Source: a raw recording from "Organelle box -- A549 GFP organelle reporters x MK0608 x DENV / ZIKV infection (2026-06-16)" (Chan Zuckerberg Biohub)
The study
Live human lung adenocarcinoma A549 cells, each well carrying one GFP organelle marker and one mCherry virus reporter, are filmed with or without virus and with the antiviral MK-0608 (an inhibitor of viral genome replication) or DMSO vehicle.

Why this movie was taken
It is one of 16 fields from well D4 (Zika virus plus 30 uM MK-0608), in a collection comparing drug and infection arms; nobody chose it for what it shows. Top left: GFP-SEC61B (endoplasmic reticulum), maximum projection that may miss part of the cell depth. Top right: label-free phase, one plane. Bottom left: mCherry pAL17, a ZIKV translocation sensor; from general knowledge, not the record, such sensors are ER-anchored and enter the nucleus once the viral protease cuts them. Bottom right: merge, GFP green, mCherry magenta. Four frames at 0, 6, 12 and 18 h after the first; filming began a few hours after virus addition, dose not given. 0.353 µm per pixel in the movie file. Gamma 0.7, fixed contrast, bright parts may saturate; no bleaching, drift or focus correction. Cells can move, divide or detach unseen between frames.

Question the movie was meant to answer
With virus and MK-0608 present, do the sensor's location, the ER marker or the cells change over 18 h, and how?

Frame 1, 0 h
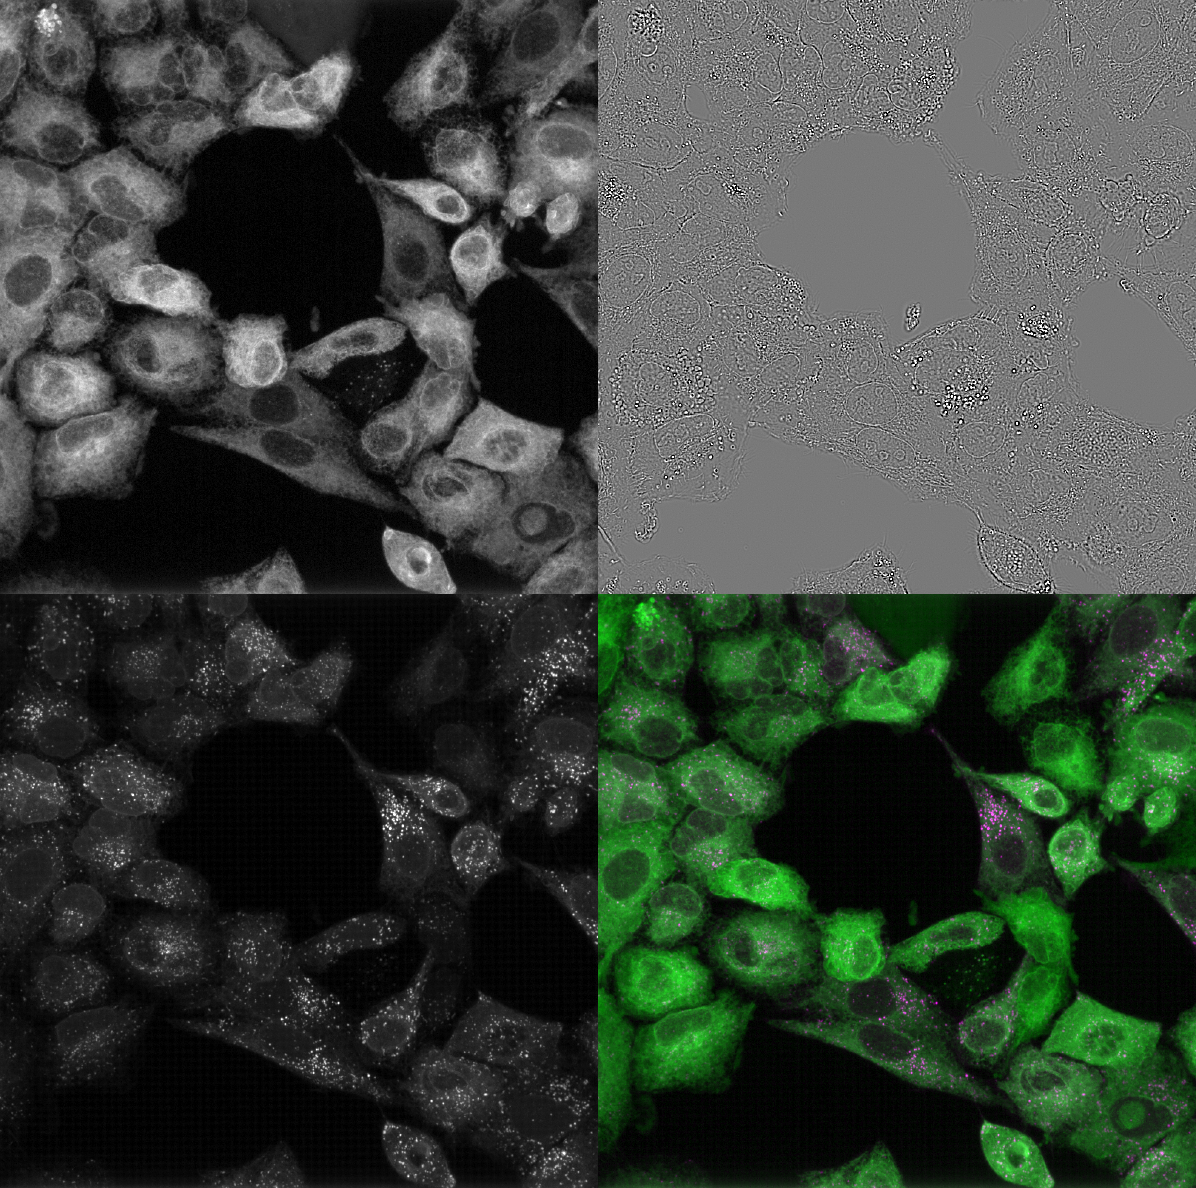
These A549 cells carry two reporters that share the ER, where Zika virus translates its polyprotein and builds its replication sites. GFP-SEC61B, a translocon subunit, marks ER membrane, including the nuclear envelope. The pAL17 sensor is probably tethered to the ER until the viral NS2B-NS3 protease cuts it, freeing mCherry to enter the nucleus. MK-0608 (7-deaza-2'-C-methyladenosine) is a nucleoside analogue that inhibits Zika virus RNA production in Vero cells [PMC4862633]. Incoming genomes could still be translated, but without amplification protease should stay scarce, so the movie tests whether the sensor stays out of the nucleus and the ER keeps its form.

At this point, a few hours after virus addition, the cells look uncommitted to infection. They form a spread but incomplete epithelial sheet, with SEC61B filling the cytoplasm and outlining nuclear rims around darker nuclei. Sensor signal is faint in the cytoplasm and at some nuclear rims, with bright, often perinuclear puncta; no nucleus is filled. Uninfected fields carry the same puncta, so they are not a viral structure; mCherry accumulating in lysosomes is a likely guess. Expression varies between cells, and one granular cell beside the central gap shows almost no ER marker or sensor, so it could not report. A few small, rounded cells on the right may be stressed or recently divided, and a compact, bright, granular body at the upper left is probably a dying cell. Uninfected and vehicle-treated infected fields also lack filled nuclei now, so their absence here reflects early timing or missed infection and cannot yet show drug protection.

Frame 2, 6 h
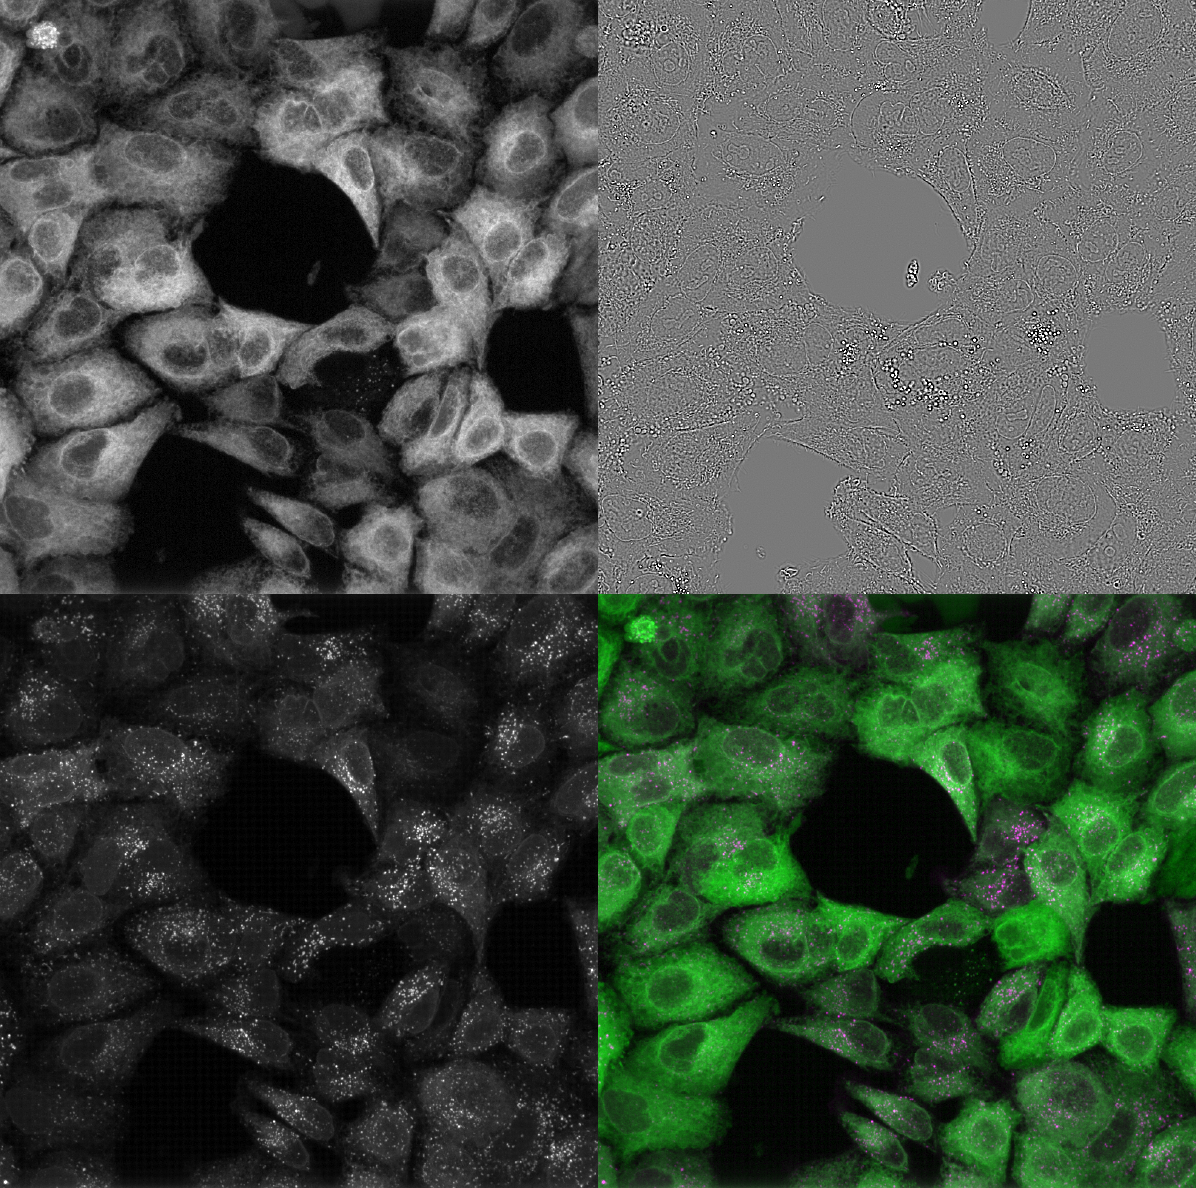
The cells are still behaving like a growing, motile epithelial population, with no sign of a spreading infection. They have closed in on the central gap and occupied much of the lower one, through migration, spreading and probably division, halving the cell-free area from about 27% to 13% of the field. The weakly SEC61B-positive, puncta-rich cell on the central gap's right edge has given way to two similar neighbours. Likewise, the two pale, elongated cells below appear to have become about four, their matching reporter levels suggesting sister pairs, though six hours hides the mitoses. The small rounded cells on the right are no longer there; they may have re-spread after division, or detached.

The pAL17 sensor remains in puncta, weak cytoplasmic signal and some nuclear rims, without clearly filling a nucleus, so there is no evidence of substantial protease cleavage. SEC61B still extends through the cytoplasm around well-defined nuclei, without obvious ER collapse. This fits blocked genome amplification, but it is weak evidence for it: vehicle-treated infected fields have only one or two clearly filled nuclei at this time, although one of them already shows compact ER beside several nuclei. The compact, bright, granular body at the upper left persists from 0 h and is probably a dying cell, of unknown cause.

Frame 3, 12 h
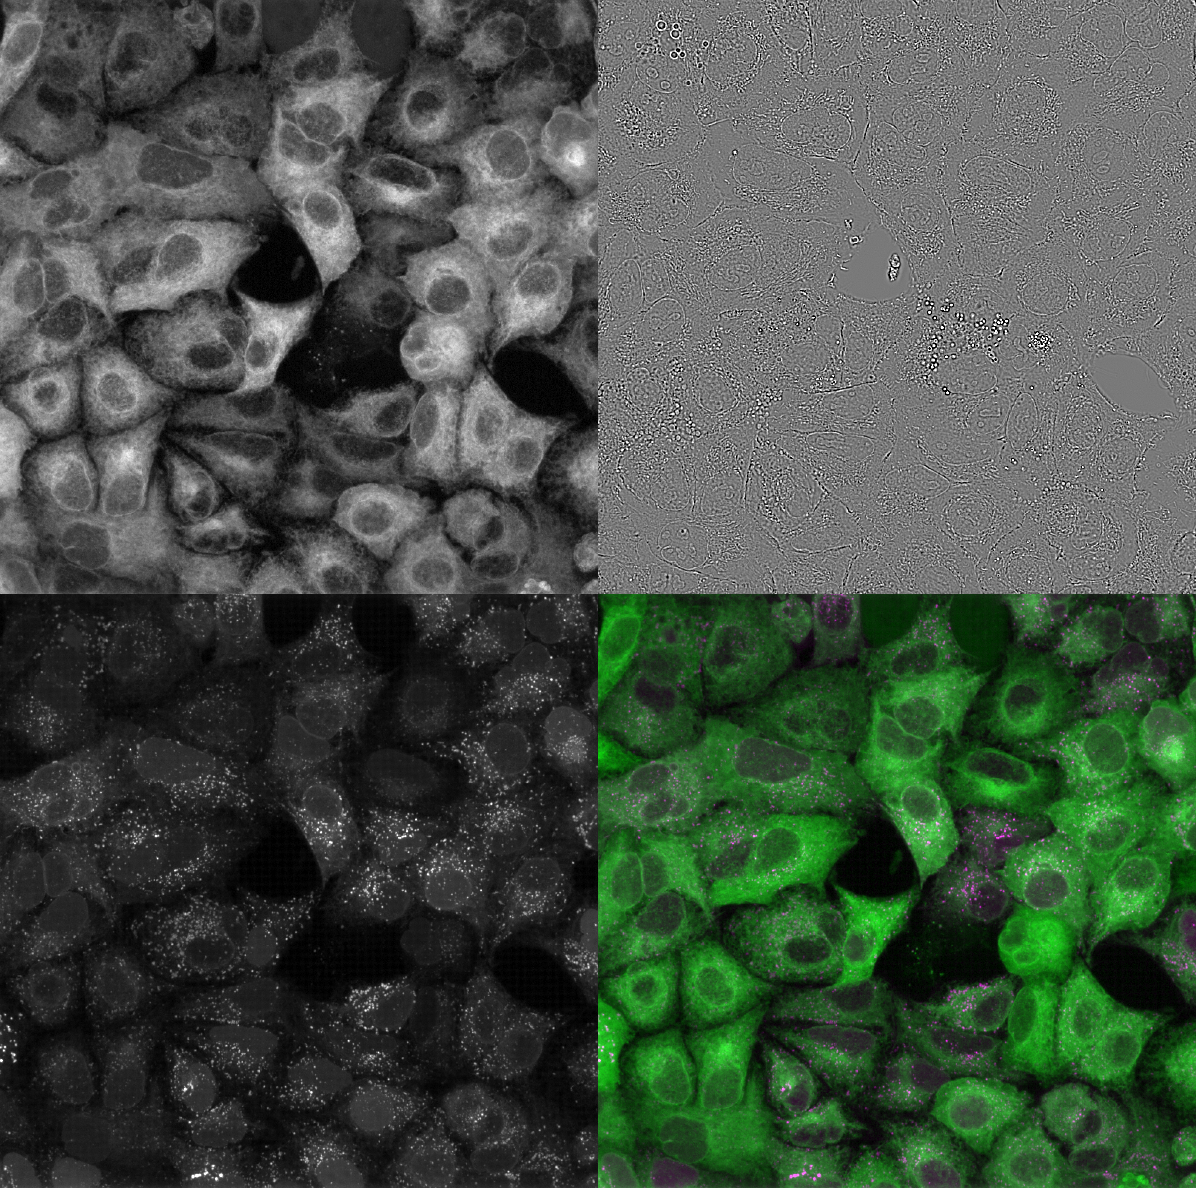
The sheet is still healing its gaps, but in a few cells the sensor has begun to enter the nucleus. Cells have filled the lower gap and reduced the central one to a small pocket, so migration and spreading remain active. The compact granular body at the upper left is gone, and round, refractile vesicles now lie in the cell at that place; a neighbour engulfing its remains is one guess. Another blebbed body at the lower right is probably a dying cell.

A handful of nuclei, mainly toward the lower and right edges, now hold diffuse mCherry above the surrounding cytoplasm. Others have only drawn level with it, and most remain at or below it. Puncta persist, so this is partial. Low-level protease cutting, from translated incoming genomes or incompletely blocked replication, is the likely source. Slow nonviral cleavage or rising reporter expression fits poorly, because uninfected cells, with or without MK-0608, show no such nuclear gain at this time. In vehicle-treated infected fields many nuclei are already strongly filled, so these cells lag behind.

SEC61B still surrounds intact nuclei, but several cells have concentrated ER beside the nucleus. One rounded cell at the right edge combines this with a filled nucleus, making it a strong candidate for infection. Zika virus is known to cluster replication vesicles and modified ER on one side of the nucleus in A549 cells [PMC13288479]; crowding and rounding can also stack ER thicker in projection, so the milder cases stay ambiguous.

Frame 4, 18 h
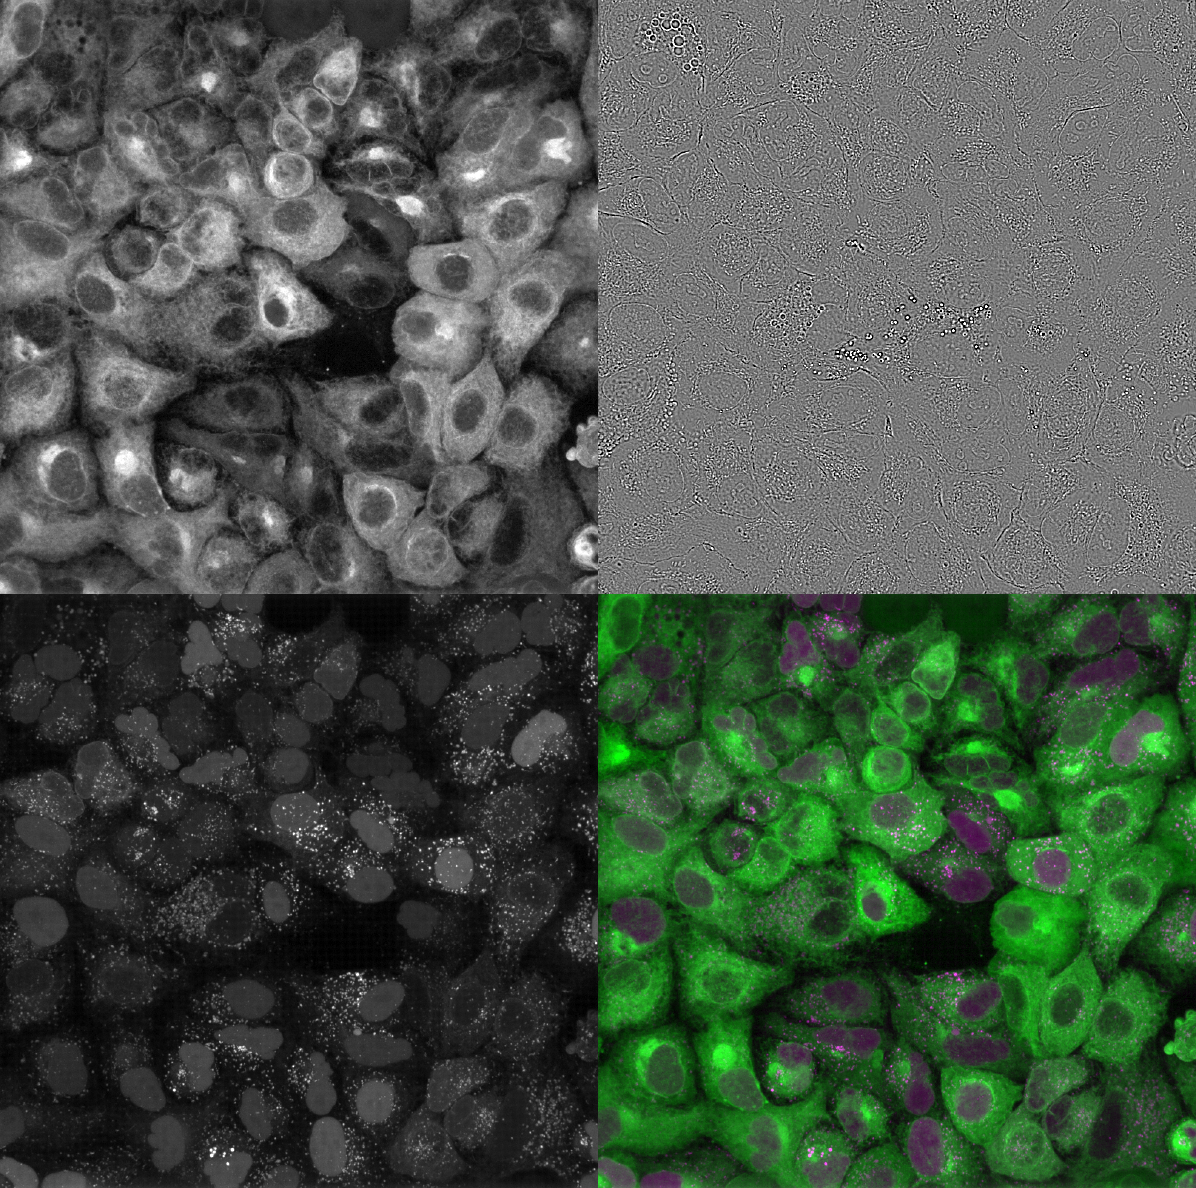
Many cells now look infected despite MK-0608. The sensor fills roughly thirty or more nuclei, commonly two to three times above the neighbouring cytoplasm, whereas at 12 h only a handful exceeded it. Filled cells have largely lost their sensor-marked nuclear rims, as expected if viral protease has accumulated and cut the ER tether. SEC61B has also condensed into compact masses beside the nucleus, some pressed against indented nuclei. This fits ER remodelling around flavivirus replication sites, though the marker cannot show replication itself.

The right-edge candidate from 12 h apparently shows both changes. Uninfected cells kept as long, with or without the drug and at least as crowded, show neither filled nuclei nor compact ER masses, so infection rather than drug or crowding stress is the best explanation. Vehicle-treated infected fields reached this state by 12 h and now have brighter nuclei, so MK-0608 probably delayed and weakened the response, by roughly six hours, without preventing it; only one well per arm supports this. Response is uneven: some right-hand neighbours keep dark nuclei and reticular ER, suggesting different infection times, doses or drug activation.

Cells have filled the open central pocket and almost all of the right-hand gap; the remaining dark patch holds a granular, SEC61B-poor cell. A blebbed cell at the right edge is probably dying, cause unknown.

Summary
These A549 cells report infection at the ER. SEC61B marks the membrane where Zika virus builds its replication sites, and the pAL17 sensor should leave that membrane for the nucleus once viral protease cuts it. MK-0608 should limit protease by blocking genome amplification.

At 0 and 6 h the sensor stayed in puncta, faint cytoplasm and some nuclear rims, and the ER spread around dark nuclei, while cells moved and probably divided into the gaps. By 12 h a handful of nuclei held sensor above the cytoplasm, and several cells had gathered ER beside the nucleus. By 18 h roughly thirty or more nuclei were filled, many cells carried compact juxtanuclear SEC61B masses, and the sheet was nearly closed.

The simplest explanation is viral protease activity with ER remodelling in many, but not all, cells: uninfected fields, with or without MK-0608, showed neither change. Neither genome replication nor virus release was seen. Widespread death did not occur, although occasional blebbed or granular bodies, probably dying cells, were present from 0 h onward.

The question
Yes, all three changed. The sensor shifted from puncta and rims (0 and 6 h) to nuclear signal in a few cells (12 h) and clear nuclear filling in many (18 h). SEC61B went from mostly reticular to condensed beside the nucleus, hinted at 12 h and plain at 18 h. The cells crowded, and cell-free area fell from about 27% to under 1% of the field.

Comparison fields explain why. Uninfected cells closed their gaps too, so crowding is ordinary growth. Filled nuclei and compact ER masses appeared only with virus. With virus and vehicle, two fields each had about 16 detected filled nuclei at 12 h, against two or three in two MK-0608 fields. By 18 h counts were similar (29 and 30 against 29 and 23), but vehicle nuclei stood six to eight times above the cytoplasm and drug-treated ones about three. MK-0608 therefore probably delayed the response by roughly six hours and weakened it, without preventing it. With one well per arm, differences in dose or cell density between wells could contribute. Six-hour spacing leaves the order within single cells uncertain.

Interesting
1. Nuclear sensor and ER condensation are not tightly matched in degree. At 18 h the central cell with one of the brightest nuclei has only a thin SEC61B crescent at its nuclear rim, and its SEC61B-poor neighbours have filled nuclei with only small, faint ER condensations, whereas the cell just below has a bright ER mass and a dimmer nucleus. Cleavage may precede remodelling, or reporter expression may set each signal's brightness. Confidence is moderate. Imaging every 30 minutes, then staining NS3 and double-stranded RNA, would test this.

2. Likely related cells respond alike. The central pair, and the low-SEC61B group below it, all show filled nuclei at 18 h. Daughters may inherit infection, virus may spread locally, or these clones may simply express more sensor relative to SEC61B. Confidence is low, since divisions were unseen. Lineage tracking and an uncleavable sensor would separate these.

3. Granular and vacuolated cells persist. Refractile granules remain in the SEC61B-poor central cell throughout, and uninfected cells also contain granules, so these need no virus. Large round vesicles that exclude SEC61B appear at the upper left by 12 h, where a granular, probably dying body had lain at 0 and 6 h, and remain at 18 h. They could be lipid droplets, vacuoles or lysosomes digesting engulfed remains. The structures are certain, their identity and the link to the dying cell are not. Lipid-droplet and LAMP1 staining would tell.

